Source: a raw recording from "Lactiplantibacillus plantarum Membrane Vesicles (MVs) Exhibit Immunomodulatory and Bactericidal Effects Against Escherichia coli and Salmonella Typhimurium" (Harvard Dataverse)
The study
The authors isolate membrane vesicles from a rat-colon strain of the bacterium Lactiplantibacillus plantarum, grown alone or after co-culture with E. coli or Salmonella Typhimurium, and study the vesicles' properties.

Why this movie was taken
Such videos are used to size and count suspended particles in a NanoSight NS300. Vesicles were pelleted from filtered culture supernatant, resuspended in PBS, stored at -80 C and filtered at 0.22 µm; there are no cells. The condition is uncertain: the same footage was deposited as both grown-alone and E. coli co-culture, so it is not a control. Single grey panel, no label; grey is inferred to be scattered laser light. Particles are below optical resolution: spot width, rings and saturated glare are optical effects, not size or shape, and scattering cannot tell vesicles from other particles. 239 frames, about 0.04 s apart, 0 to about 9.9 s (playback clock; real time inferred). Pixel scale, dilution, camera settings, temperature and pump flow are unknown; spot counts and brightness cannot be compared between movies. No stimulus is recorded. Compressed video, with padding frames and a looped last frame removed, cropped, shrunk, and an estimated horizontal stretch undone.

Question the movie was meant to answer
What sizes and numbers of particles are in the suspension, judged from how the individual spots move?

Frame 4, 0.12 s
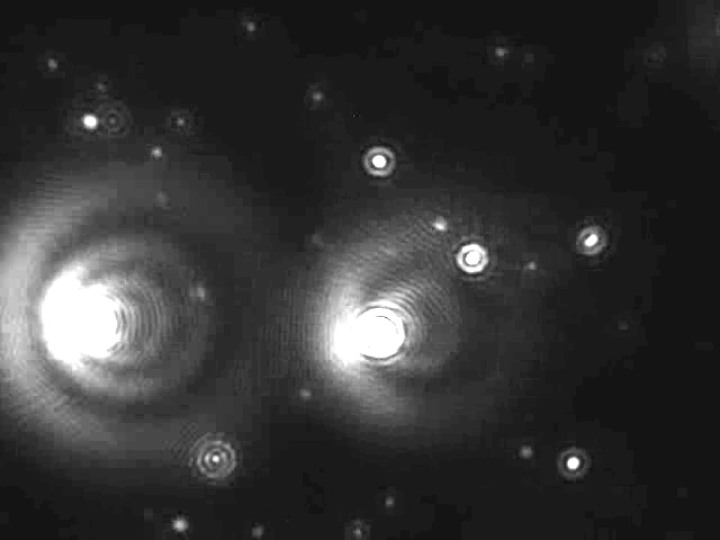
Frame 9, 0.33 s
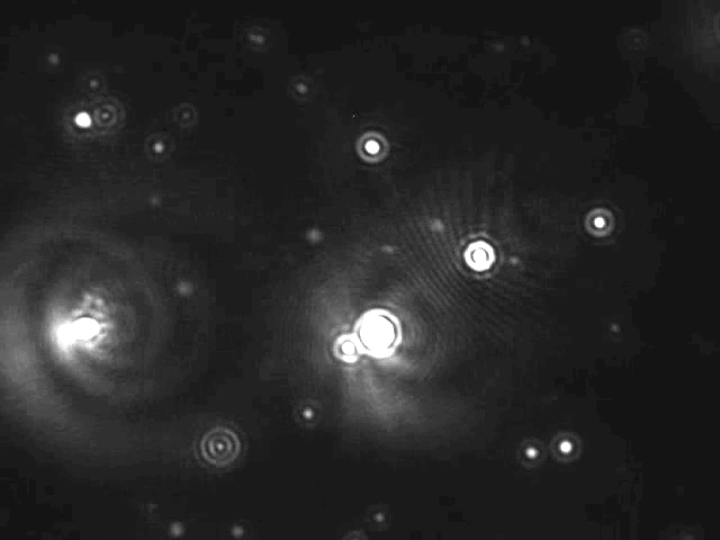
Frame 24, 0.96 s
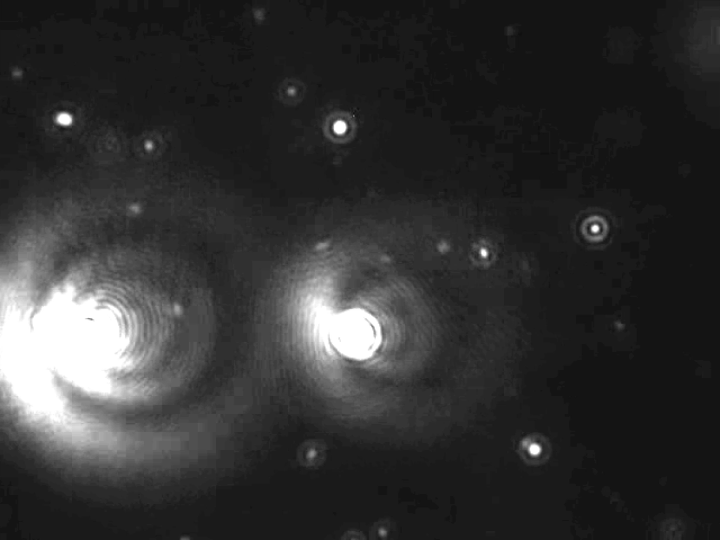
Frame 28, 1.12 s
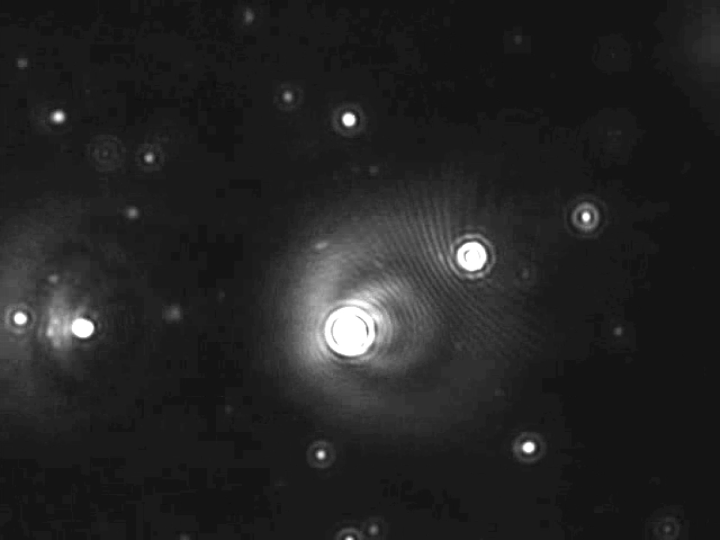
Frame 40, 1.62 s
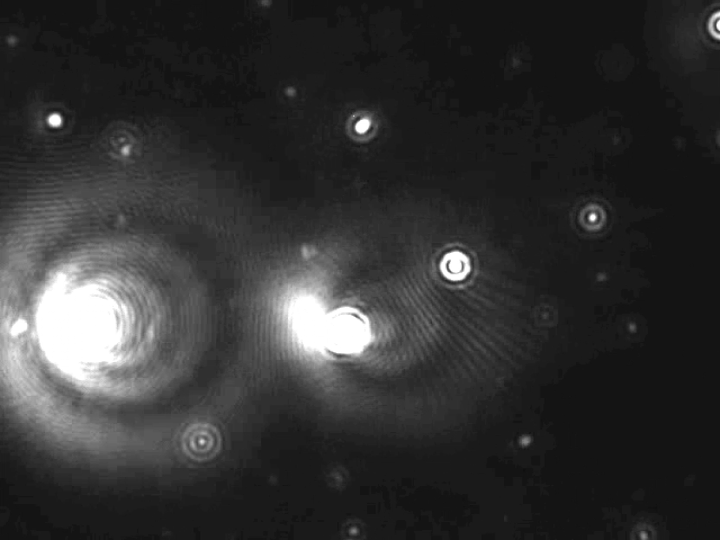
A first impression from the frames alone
A slow particle flashes on and off for about 9 s at an apparently constant depth. The frames show a broadly ringed spot at 0.12, 0.33, 1.62-1.66, 2.29, 2.54, 2.83, 3.37, 4.58, 5.66-5.91, 6.49, 7.32-8.19, 8.74 and 9.32 s. It is absent or nearly so in between. These positions join into one smooth path, slowly left and down with the shared drift, and it barely moves from 1.62 to 2.83 s. The notes treat the early and late sightings separately. Its ring pattern looks similar at each return, so depth changes alone do not explain the flashes. Slow motion with brief glints would suit a flat or rod-like object that sends light to the lens only at certain angles. A membrane sheet, wall or surface-layer fragment, crystal or filament are guesses. A round vesicle should not blink this way.

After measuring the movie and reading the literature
One drifting particle blinks on and off
One out-of-focus particle in a bacterial vesicle sample is visible in about a third of the video frames and disappears in the rest while staying at nearly the same depth, perhaps because it is not round and tumbles, although the cause was not tested.

Vesicle suspensions are sized from the jitter of particles in laser light, on the assumption that they behave as spheres. The reader noticed one defocused, broadly ringed particle that seemed to flash for nine seconds at one depth. No test of shape or orientation can be run here, no replicate exists, and one of the reader's own refuting signs, a link to surrounding glare, is partly present.

What is seen is one blinking particle. It is detected in 80 of 239 frames, 72 of them strongly. A free search of the surrounding area gives 66 strong hits, of which 65 fall on one drifting path. Its second ring stays at 16.95 +/- 0.33 px with a slight drift, so depth barely changes. In 142 frames almost nothing of the ring is left; injected rings at 12% brightness were recovered in 90% of trials, at 6% in only 31%. Very faint light may therefore remain.

The reader's timing needs correcting. The particle blinks in 44 bouts, mostly one or two frames long, with no memory beyond one frame. Whether it is slow is unsettled: at one frame it moves less than all seven bright neighbours, at five frames less than only four of them.

Could the processing have made this? There is no projection or averaging. Compression, shrinking and removal of padding frames alter faint detail and timing. They are unlikely to erase one bright ring repeatedly while another, nearby in type, remains visible in the same frames. On-frames show no excess at the keyframe periods tested.

The cause is untested. A tumbling, non-spherical or multi-part object is my best inference, at about 60%. One comparison ring dims but persists, and its brightness is unrelated to the target's. Blinking continues in 33 of 84 late frames. Brightness at the same place does not repeat, which argues against a fixed fringe. Against this, brightness follows local background in the first 130 frames (rho 0.43 and 0.49; on in 22% of dim-background against 47% of bright-background frames), weakening to 0.18 later. Changing illumination from neighbouring scatterers remains a serious rival, at about 30%. A small vesicle-sized sphere would also turn too fast for such strong frame-to-frame flicker (established physics; exposure unknown). Other spots fluctuate too, one below 12% of its median in 21 of 79 frames, though slowly.

The passages read of the source paper use the videos only for size and count. The nearest paper opened, PMC10912601, already states that a single anisotropic particle's scatter fluctuates with orientation. What is left is a single example in a bacterial-vesicle recording, of unknown identity and modest interest. It says nothing about how common such particles are.

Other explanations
1. Changing local illumination: interference with, or shadowing by, neighbouring scatterers, or a moving fringe. About 30%. For: background correlation 0.43 and 0.49 in frames 4-130, on-fraction 22% against 47%; fringed glare crosses the area. Against: 0.18, p 0.065, after frame 130; blinking persists after frame 150; total left glare explains little (rho 0.18 overall, 0.28 early, 0.08 late). Correlation could also arise if glare spreads from the target itself into the annulus. Not excluded, and it may act together with tumbling.
2. Depth movement through the beam or focus, about 4%. Against: ring radius SD is 2% and loss takes one frame. An object at the edge of the beam is not excluded.
3. Different particles in turn, about 1%. Against: 65 of 66 free-search hits fall on one path.
4. Compression, keyframes or removal of padding frames, about 4%. Against: no excess at seven tested periods, and the comparison ring persists in the same frames. Compression may erase faint rings; injections were made after decoding, so they do not test this.
5. Whole-field laser or exposure fault, about 1%. Against: the comparison ring and neighbours remain lit.

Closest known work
Nearest opened: PMC10912601 (passages). Same: it states that intensity from a single randomly oriented dipolar particle fluctuates and carries shape information. Differs: engineered structured illumination, no vesicles, no NTA video.
PMC13084620 (passages). Same: rotation of anisotropic particles modulates scatter. Differs: ensemble DLS of gold and hematite particles.
PMC3760643 (opened with flicker and shape words): EV sizing by NTA; the only passage returned concerns relative scattering intensity.
PMC12779142 (source, passages): same sample type, no flicker in passages seen.
PMC5429696 and PMC7835369 (abstracts only): orientation-dependent luminescence or laser emission.
Left as new: only one descriptive example in a bacterial-vesicle NTA video, cause untested. No such report was found, but the search covers titles and abstracts only.

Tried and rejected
- Local-background correlation from a box containing the ring (0.60): self-inclusive; replaced by an outside annulus.
- My first MSD searched near an interpolated path, which could limit steps; repeated with a free search. My first verdict that the particle is plainly not slow was too strong.
- The late background correlation in a check (p 0.055) was not enough to dismiss illumination; splitting the early movie showed a stronger link.
- Stationary fringe pattern: not supported by the same-place test.
- Tracks with peak strength about 3-5 include compression texture; not used as controls.
- The max/min of 87846.9 in a check is an image-edge error; discarded.
- Neighbour correlations of 0.29 (p 0.008) and -0.32 (p 0.004) have opposite signs; reported, not explained.
- No absolute size or rotation time: scale, exposure and temperature unknown.

